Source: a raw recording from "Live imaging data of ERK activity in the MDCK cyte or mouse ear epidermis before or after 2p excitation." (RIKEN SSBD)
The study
The authors use 2paRAF, an optogenetic RAF1 switch built on CRY2 fused to mTagBFP2, which absorbs two-photon light and passes the energy to CRY2. Light recruits RAF1 to the plasma membrane, upstream of ERK. ERK activity is read with a nuclear FRET sensor in MDCK cysts, mouse organoids and mouse ear epidermis.

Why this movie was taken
It is the dark baseline of a mouse organoid (intestinal, inferred) expressing 2paRAF and the sensor (EKAREV-nls, inferred). No activating light is given; activation scan and follow-up are separate recordings. Two-photon imaging at 880 nm, 10 frames, 1 min apart, 0 to 9 min; each frame is a 25-plane stack (2 µm steps, about 36 s). Panels are 170 µm wide. Left: sensor brightness, CFP + FRET (channel identity inferred). Right: FRET/CFP ratio, blue (0.80 or less) through green (1.15) to red (1.50 or more, higher ERK activity); saturated pixels grey. Brightness is a maximum projection and the ratio is read at the brightest depth, so near and far nuclei overlap. Hue outside nuclei is not an ERK readout. Images are smoothed, not registered; jagged horizontal streaks are probably artefacts.

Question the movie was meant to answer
What is ERK activity in the organoid's nuclei before photoactivation, and does it vary between nuclei or over time?

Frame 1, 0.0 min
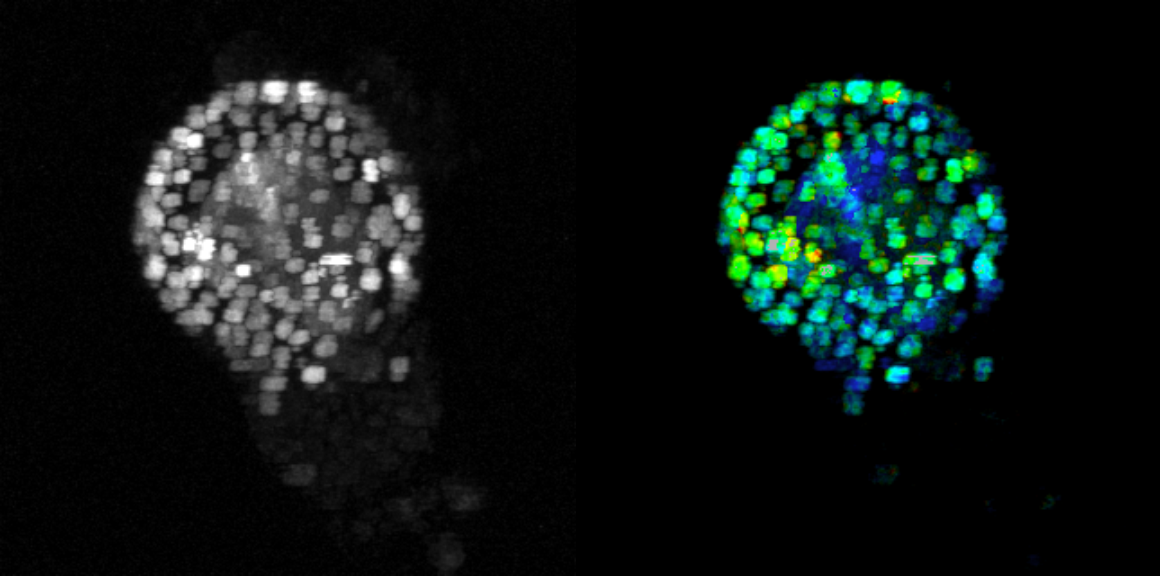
The organoid is a hollow epithelial ball, probably intestinal, with nuclei packed around a lumen; the diffuse central signal, probably shed cells or luminal contents, says nothing about ERK. In intestinal organoids studied elsewhere, ErbB2 maintains a steady basal ERK level while EGFR fires stochastic pulses in single cells; those pulses passed between neighbours only when EGF was left out of the medium [PMC5988836]. Both act through Ras, RAF and MEK. When ERK phosphorylates the nuclear sensor, its FRET/CFP ratio rises. The 2paRAF switch enters this chain at RAF1: light would bring RAF1 to the membrane, bypassing receptors. Here no activating light is given, so the nuclei should report the cells' own signalling, plus any leak from the switch.

At the start, ERK activity is low to intermediate and uneven. Most nuclei sit below the middle of the ratio scale. A loose group along one flank reads higher, as does a single nucleus near the pole far from the narrowing neck, while many nuclei toward the neck and on the opposite flank read lower. This could be differences in receptor signalling, pulsing or cell state, though overlapping depths may blend nuclei. The region beyond the neck has little sensor signal, probably from weak expression, so its ERK state is mostly unreadable. One frame cannot separate stable differences from passing pulses.

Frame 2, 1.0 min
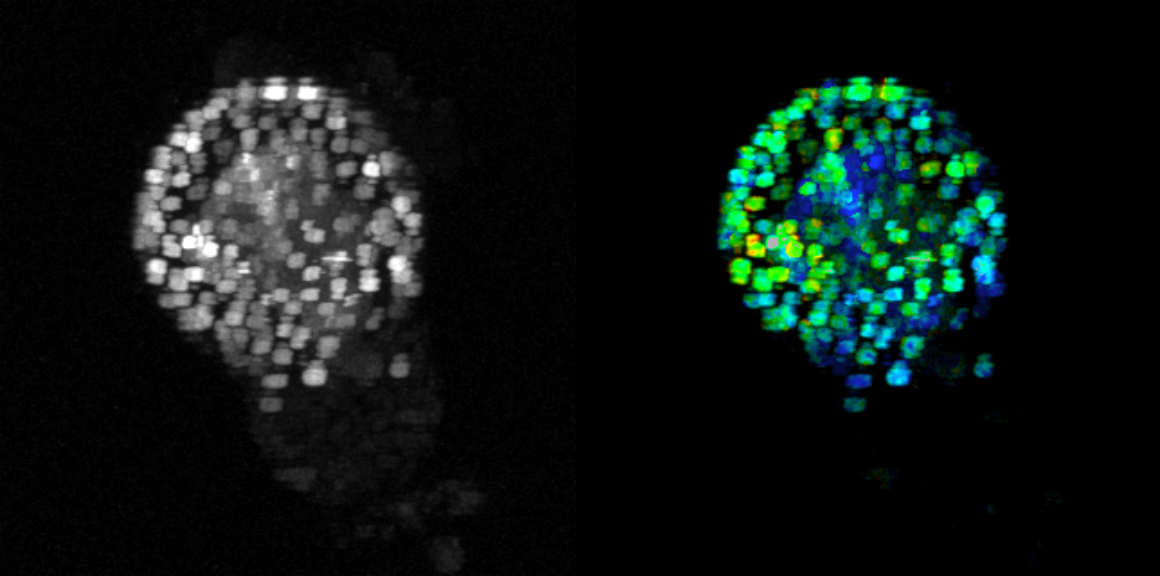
ERK activity holds its uneven pattern over this first minute. The flank group still reads highest, while most nuclei near the neck and along the opposite flank stay low, so the differences are not just noise in a single scan. Within the high group, individual nuclei change slightly, and a few at the pole far from the neck read a little higher. These shifts are small enough to come from slight movement or a different depth being sampled, so I would not call them pulses.

Persistence for one minute does not yet mean stable cell states. In other epithelia, ERK pulses typically last many minutes, and the sensor needs time to be dephosphorylated, so a slow pulse would look the same here. The organoid shows no clear shared rise, which gives no sign so far that 880 nm imaging is engaging 2paRAF, though ERK can take several minutes to respond to RAF1 recruitment.

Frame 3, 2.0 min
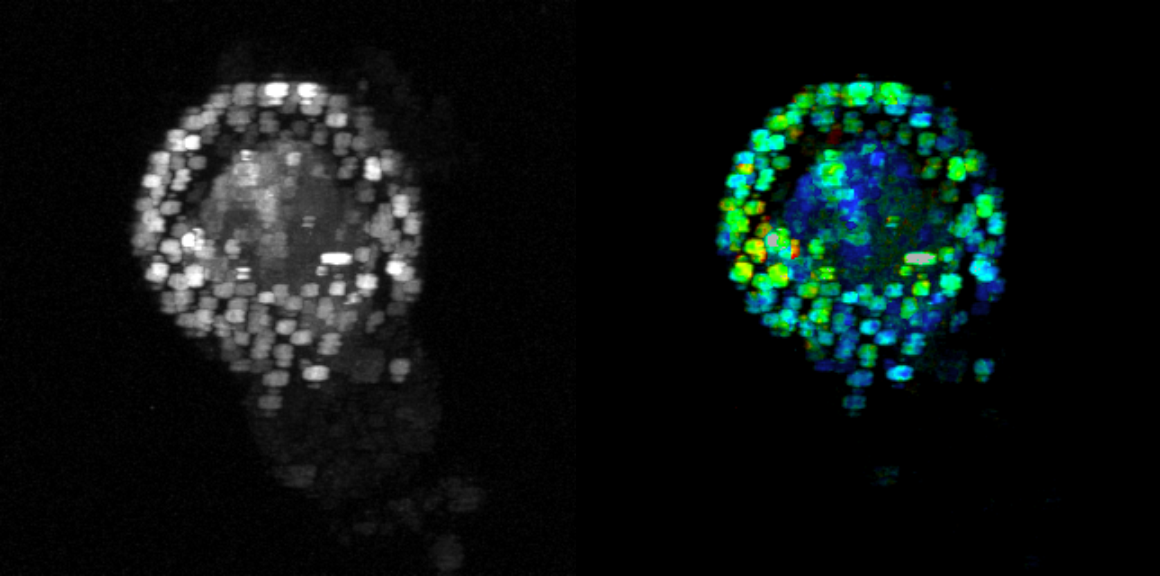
ERK activity keeps its uneven baseline through the second minute. The flank group still contains the highest-reading nuclei, while most nuclei toward the neck and along the opposite flank stay low to intermediate. Individual nuclei in the high group differ slightly from a minute ago, but no rise spreads from them into their neighbours, and the epithelium shows no shared increase that would suggest 2paRAF is being engaged.

The nuclei that lay across the lumen have largely dropped out of view, leaving a clearer ring of epithelium around the luminal contents, and the raised nucleus near the far pole has faded to a dim, high-reading patch. Losing so many cells within a minute is implausible, so the organoid probably shifted in depth and its cap left the imaged stack. Those nuclei cannot be compared with the earlier frames, and their disappearance is not a fall in ERK. A very bright, nucleus-sized body among them, saturated in streaks since the start, stays in view and is now saturated through most of its area; whether it is a sensor-rich nucleus or a shed cell, its ratio is unreadable.

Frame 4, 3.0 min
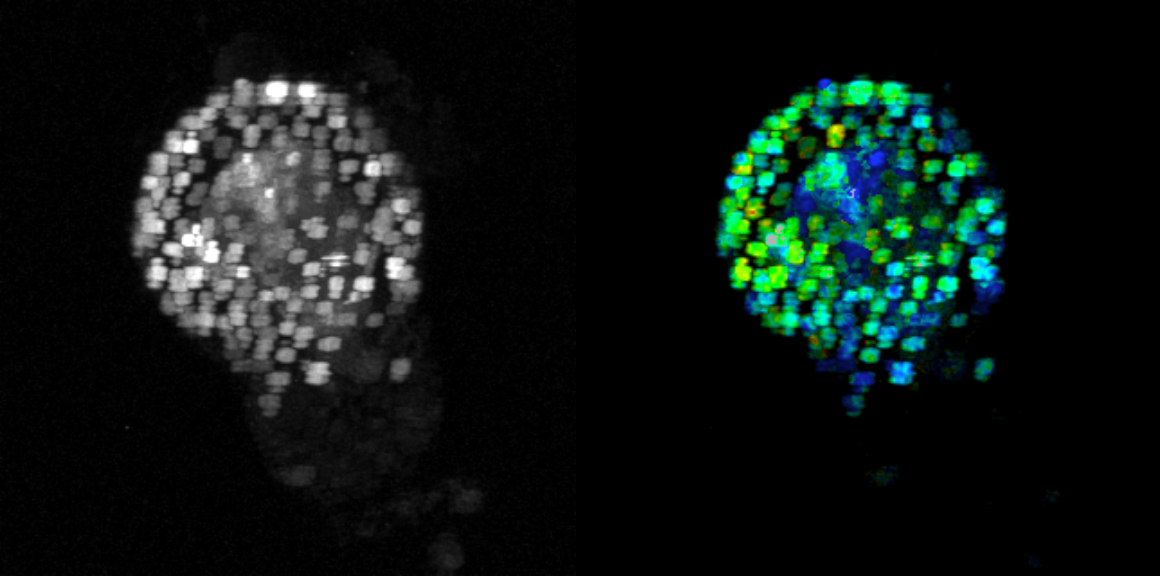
ERK activity stays at its uneven baseline, and the nuclei across the lumen are back in view, which supports the earlier reading that the organoid shifted in depth rather than lost cells. These returning nuclei mostly read intermediate, so the cap was not silent while out of view, though its activity during the gap is unknown.

The flank group still holds many of the higher-reading nuclei, and those at the neck remain low. The flank's most extreme ratios have softened, but those were mostly at nuclear edges, where movement between scan lines distorts the ratio, so I would not call this ERK switching off. The nucleus near the far pole returns with the cap and reads clearly high, close to its level in the first two frames. Its ERK was therefore raised from the start and only its visibility changed, which favours sustained activity in that cell over a new pulse. Its neighbours have not risen with it, and there is still no organoid-wide increase suggesting 2paRAF activation.

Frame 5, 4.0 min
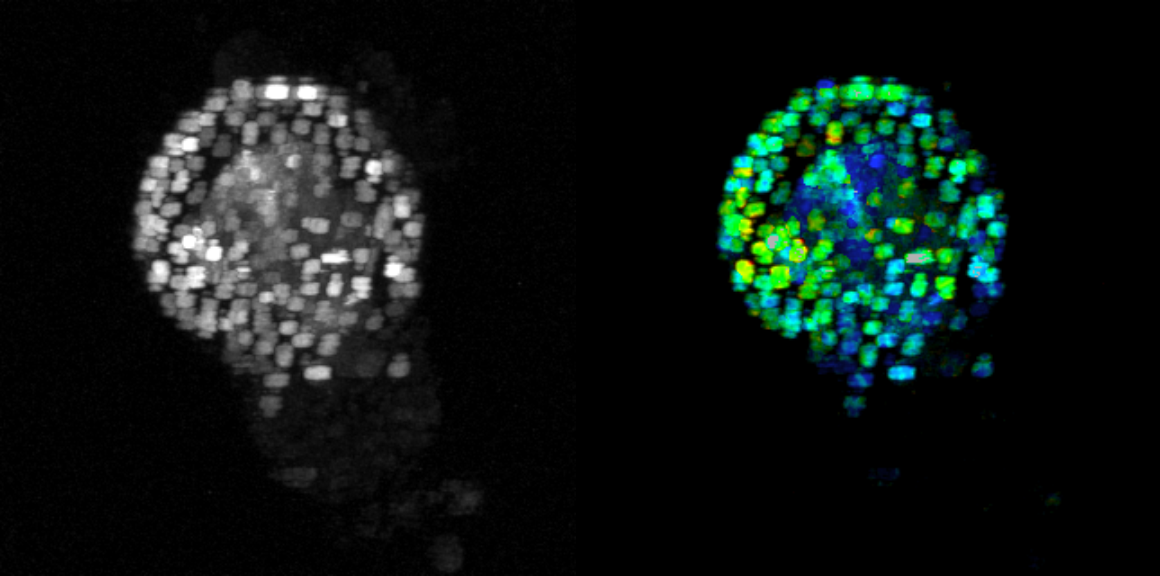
ERK activity stays uneven, with no organoid-wide rise after four minutes of 880 nm imaging. The flank group still contains many of the highest-reading nuclei, while those at the neck and much of the opposite flank remain low. The high nucleus near the far pole keeps its raised ratio, although one edge now reads higher than the rest, as movement or overlap could cause. Its neighbours have not followed, so ERK activity is not visibly spreading from it.

Across the lumen from the high flank, one or two nuclei have shifted from intermediate to higher ratios beside neighbours that stay low. This could be the start of cell-autonomous ERK pulses, but the nuclei also changed shape and position slightly, so a different depth or an overlapping nucleus is just as likely. A sustained rise in the same cells would favour a pulse. A bright nucleus nearby is now largely saturated, leaving its ERK state unreadable.

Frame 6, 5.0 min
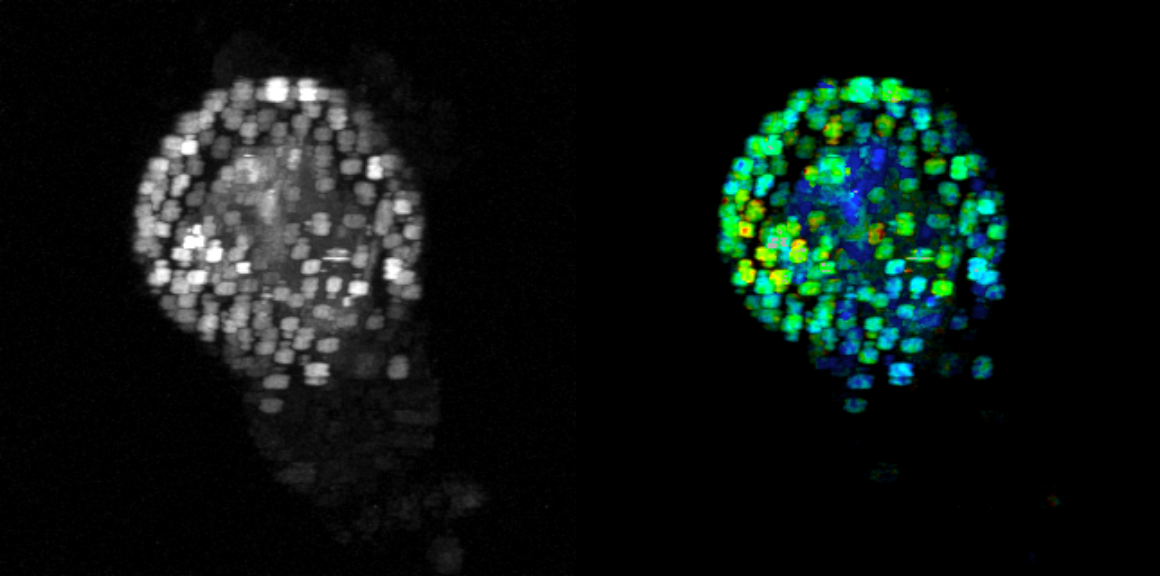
ERK activity remains mosaic after five minutes, with the high flank and low neck still in place and no shared rise to suggest that imaging is engaging 2paRAF.

Of the nuclei across the lumen flagged a minute ago, one keeps its raised ratio, while a neighbour has dropped back to low. A one-minute reversal is fast for a sensor that must be dephosphorylated, so changing depth or overlap explains the drop better than a finished pulse. The persistent nucleus remains a candidate.

In the flank group, one nucleus now reads very high at its centre rather than only at its rim, so movement is a weaker explanation, though the jump still needs a second time point. The high nucleus near the far pole stays raised, and a second nucleus about 15 µm from it steps up across its whole area, from about 1.05 to 1.2, with little change in brightness. A dimmer nucleus between them stays low, so this looks like a separate cell firing rather than ERK spreading, if overlap is not to blame. A dim nucleus over the lumen, raised a minute ago, also stays high. The luminal contents read low, so mixing with them would hide a rise rather than create one, although weak signal makes the value noisy.

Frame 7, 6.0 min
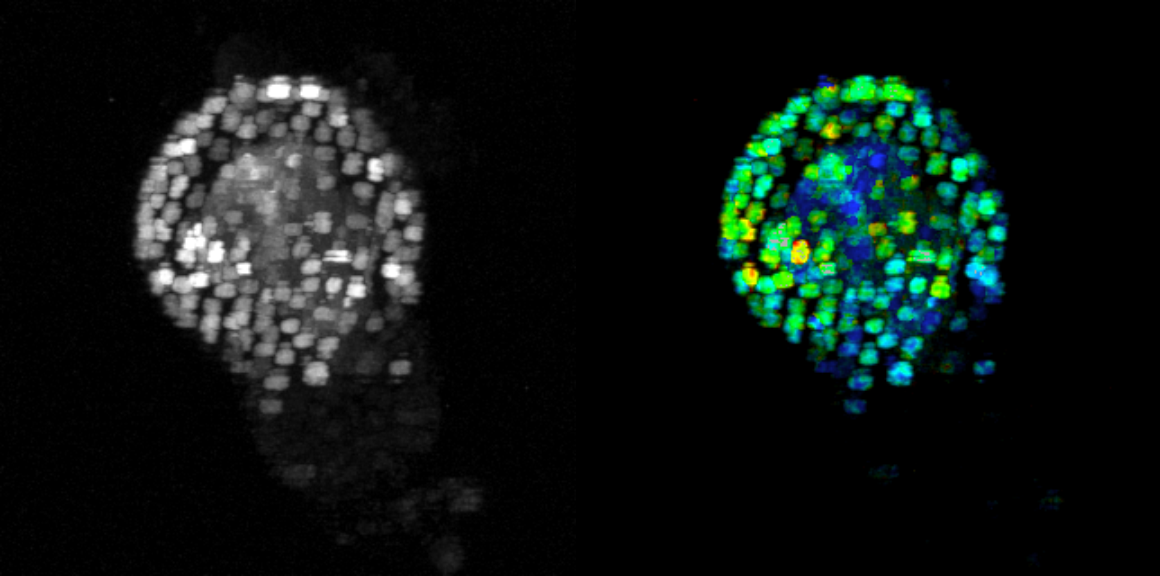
ERK activity keeps its mosaic baseline at six minutes, with individual flank nuclei diverging rather than the group rising together. One nucleus on the lumen side of this group, already raised a minute ago, now reads higher across most of its area, and another nearer the outer edge has also climbed. Their neighbours do not climb with them, so ERK is not visibly spreading between cells. The rise could be a cell-autonomous pulse, but the brighter of the two is partly saturated, and both need to hold.

The flank nucleus that jumped at five minutes has lost its very high centre yet stays raised, so the peak was probably a sampling effect on top of a real elevation. The second nucleus near the far pole holds its new level, which strengthens a real ERK rise there, and another at the pole's outer rim now steps up, though a low-reading body overlaps it. The nuclei between stay low, so these cells are not rising as a front. The candidate across the lumen and the dim nucleus over the lumen both stay high. Neck nuclei remain low, with still no sign of 2paRAF engagement.

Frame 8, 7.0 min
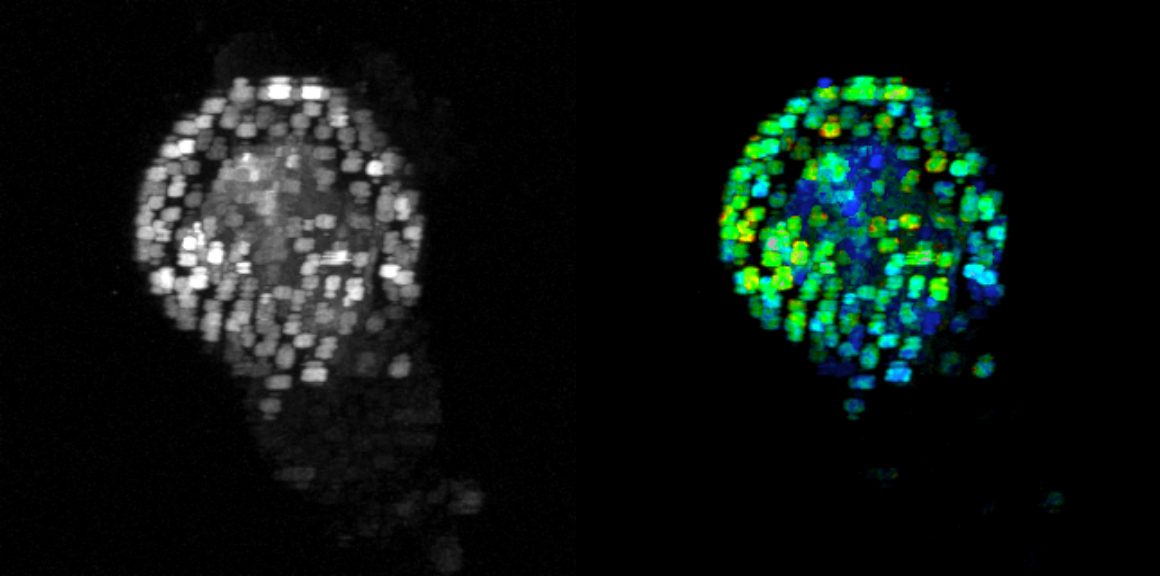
ERK activity stays mosaic, and the two flank nuclei that climbed a minute ago have not held their peaks. The one on the lumen side falls from very high to moderately raised, with saturated pixels inside it, and the outer one also softens. A pulse that fully rose and fell this quickly is unlikely given how slowly the sensor resets, so I would read both as moderately active cells whose peaks were exaggerated by movement, sampled depth or saturation.

The steadier cells are more informative. The nucleus near the far pole and the candidate across the lumen both remain raised beside lower neighbours, and the two pole nuclei that stepped up at five and six minutes hold their levels. A step that is kept for minutes favours real ERK changes in single cells over scan noise. A dim, isolated nucleus beside the neck now reads higher, but patchily and at its edges, so this needs another time point. The low pair on the opposite flank stays low, and there is still no clear shared rise suggesting that 880 nm imaging engages 2paRAF.

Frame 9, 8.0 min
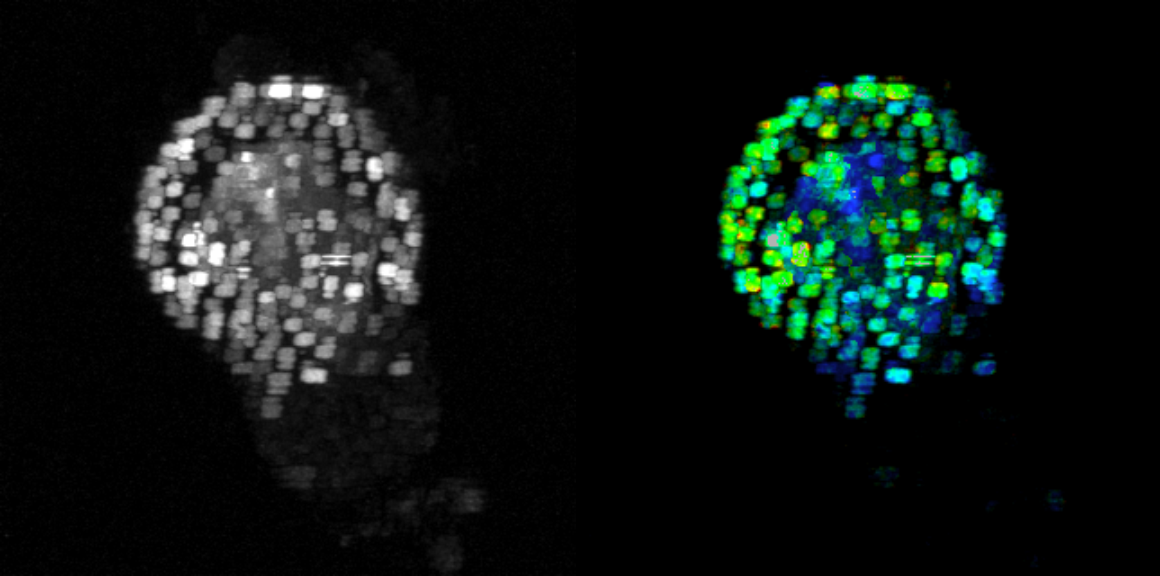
ERK activity stays mosaic at eight minutes, and the cells with steady readings keep them. The nucleus near the far pole and the two that later rose near it remain raised, while the candidate across the lumen stays above low neighbours, its highest ratio now along one edge. The flank group keeps many higher-reading nuclei, and the low pair opposite stays low. This favours differences in ERK level between cells that outlast several minutes, perhaps from uneven ErbB2 or EGFR signalling, although a slow pulse could still fit.

The isolated nucleus beside the neck is low again, so its patchy rise was probably a movement or depth effect. Some outer flank nuclei soften, but saturation and shifting overlap prevent reading that as ERK shutting off.

A small upward drift has become visible: the typical nucleus now reads about 1.06, against 1.03 at the start, mostly in the half toward the far pole, while neck nuclei stay near 0.96. Slow ERK activation, a slight change in sampled depth or uneven bleaching could each cause this. In neurons with another optogenetic RAF, five minutes of light raised phosphorylated ERK 2.8-fold [PMC12803210], so so small and regional a drift argues against strong 2paRAF engagement by 880 nm imaging, but not against weak activation or a constant leak.

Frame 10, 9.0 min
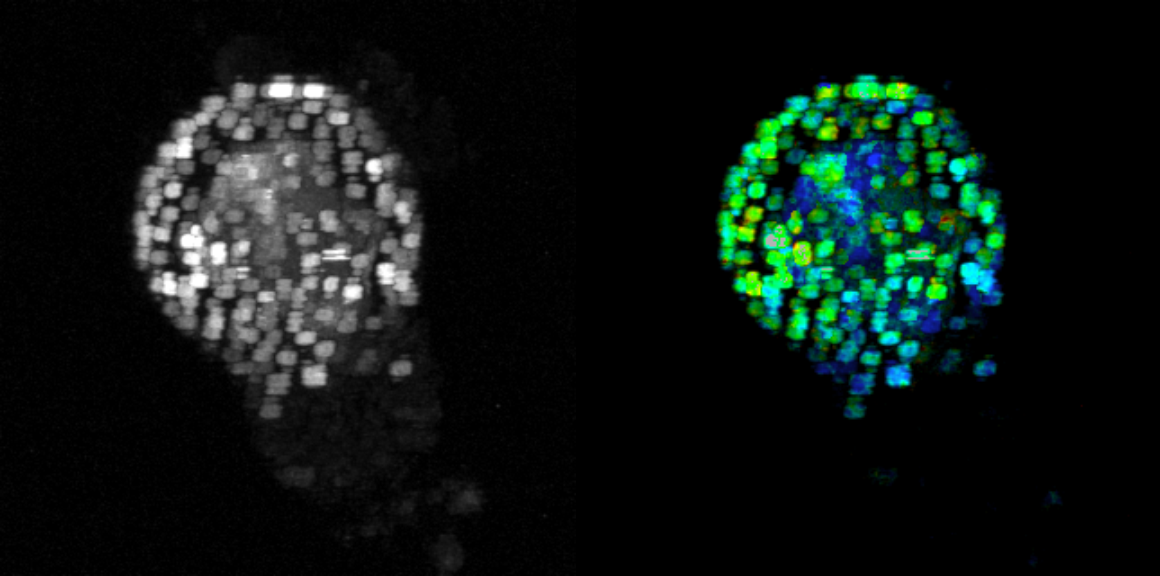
ERK activity ends the baseline nearly as it began, uneven between nuclei, apart from a slight upward drift toward the far pole. The long-raised nucleus there, the two that stepped up beside it, and the candidate across the lumen all stay raised, while the low pair opposite the high flank remains low. That persistence favours cell-to-cell differences in ERK level lasting several minutes, although nine minutes could still fall within a slow pulse.

The flank keeps several high nuclei, but some outer ones read slightly lower, and a bright neck nucleus stays low while its outline changes. A dim nucleus between the raised pole cells now reads higher too, and another across the lumen, which has edged up patchily, turns high in places; with such weak signal a depth or movement effect is as likely as a new pulse, and no later frame can test either.

The raised pole cells appeared one by one with low nuclei between them, so no convincing ERK wave appears. The low-to-intermediate baseline argues against strong 2paRAF activation by imaging, but without a switch-free control, constant leak or weak, slow activation cannot be excluded.

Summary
In this probably intestinal organoid, nuclei report ERK through a sensor whose FRET/CFP ratio rises on phosphorylation. ERK normally lies downstream of receptors, Ras, RAF and MEK; 2paRAF would enter at RAF1, but no activating light is given. At 0 min ERK activity is low to intermediate and uneven: a loose flank group reads higher (about 1.17), while many nuclei near the neck and on the opposite flank read lower (about 0.96). At 2 min nuclei across the lumen leave view and by 3 min they return, probably a depth shift rather than cell loss. One nucleus near the far pole is raised from 0 to 9 min, apart from that gap. A few cells step up and stay up: a candidate across the lumen at 4 min, and two more nuclei near the far pole at 5 and 6 min, with low nuclei between them. Sharp flank peaks at 5 to 6 min soften within a minute, too fast to be convincing complete pulses. No wave visibly spreads between cells. The typical nucleus drifts up only slightly, from about 1.03 to 1.06, mostly toward the far pole, so nothing suggests that 880 nm imaging strongly engages 2paRAF.

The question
The movie answers this partly. Before photoactivation, ERK activity is mostly low to intermediate and clearly varies between nuclei: the high flank and low nuclei near the neck are visible at 0, 2, 5, 7 and 9 min. Over time the overall pattern holds, and the drift is far smaller than the differences between nuclei; slow ERK activation, changing depth or uneven bleaching could cause it. Many single-nucleus shifts reverse quickly or sit at nuclear edges, so movement, depth or saturation explains them as well as ERK does, but a few whole-nucleus steps last three minutes or more and are better candidates for real ERK changes. Persistent high and low cells favour differences lasting minutes. Nine minutes cannot exclude slow pulses, since ERK pulses last 20 to 30 minutes in mammary epithelial cells [PMC6387119], and without a switch-free control the baseline may include dark leak or early activation by imaging.

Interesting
1. The high flank faces a lower flank across the lumen, and many neck nuclei read low. This could be a regional ERK domain set by receptor signalling or cell state, or a depth and brightness bias, since brighter nuclei tend to read somewhat higher. In other intestinal organoids basal ERK depends on ErbB2 and pulses on EGFR [PMC5988836]. Confidence is moderate for the pattern, low for the cause. Tracking nuclei in 3D, then staining for phospho-ERK and cell-type markers, with ErbB2, EGFR or MEK inhibition, would test it.

2. Several raised nuclei keep low neighbours for minutes, and three of them lie near the far pole, where two rose one after the other. This could reflect cell-autonomous pulses, as seen in organoids grown with EGF [PMC5988836], a local ligand source, or uneven 2paRAF leak or activation by imaging. Confidence is low to moderate. Hour-long recording, comparing ratio with mTagBFP2 level and with switch-free organoids, would separate these.

3. The tissue beyond the neck carries little sensor signal, with a fairly abrupt boundary. It may be a bud whose cells silenced the transgene, as FRET sensors can be in mouse intestinal epithelium [PMC6387119], a clonal patch that never expressed it, or dying or out-of-focus tissue. Confidence is high that signal is weak, low on why. A DNA dye, a viability dye and crypt markers would tell.

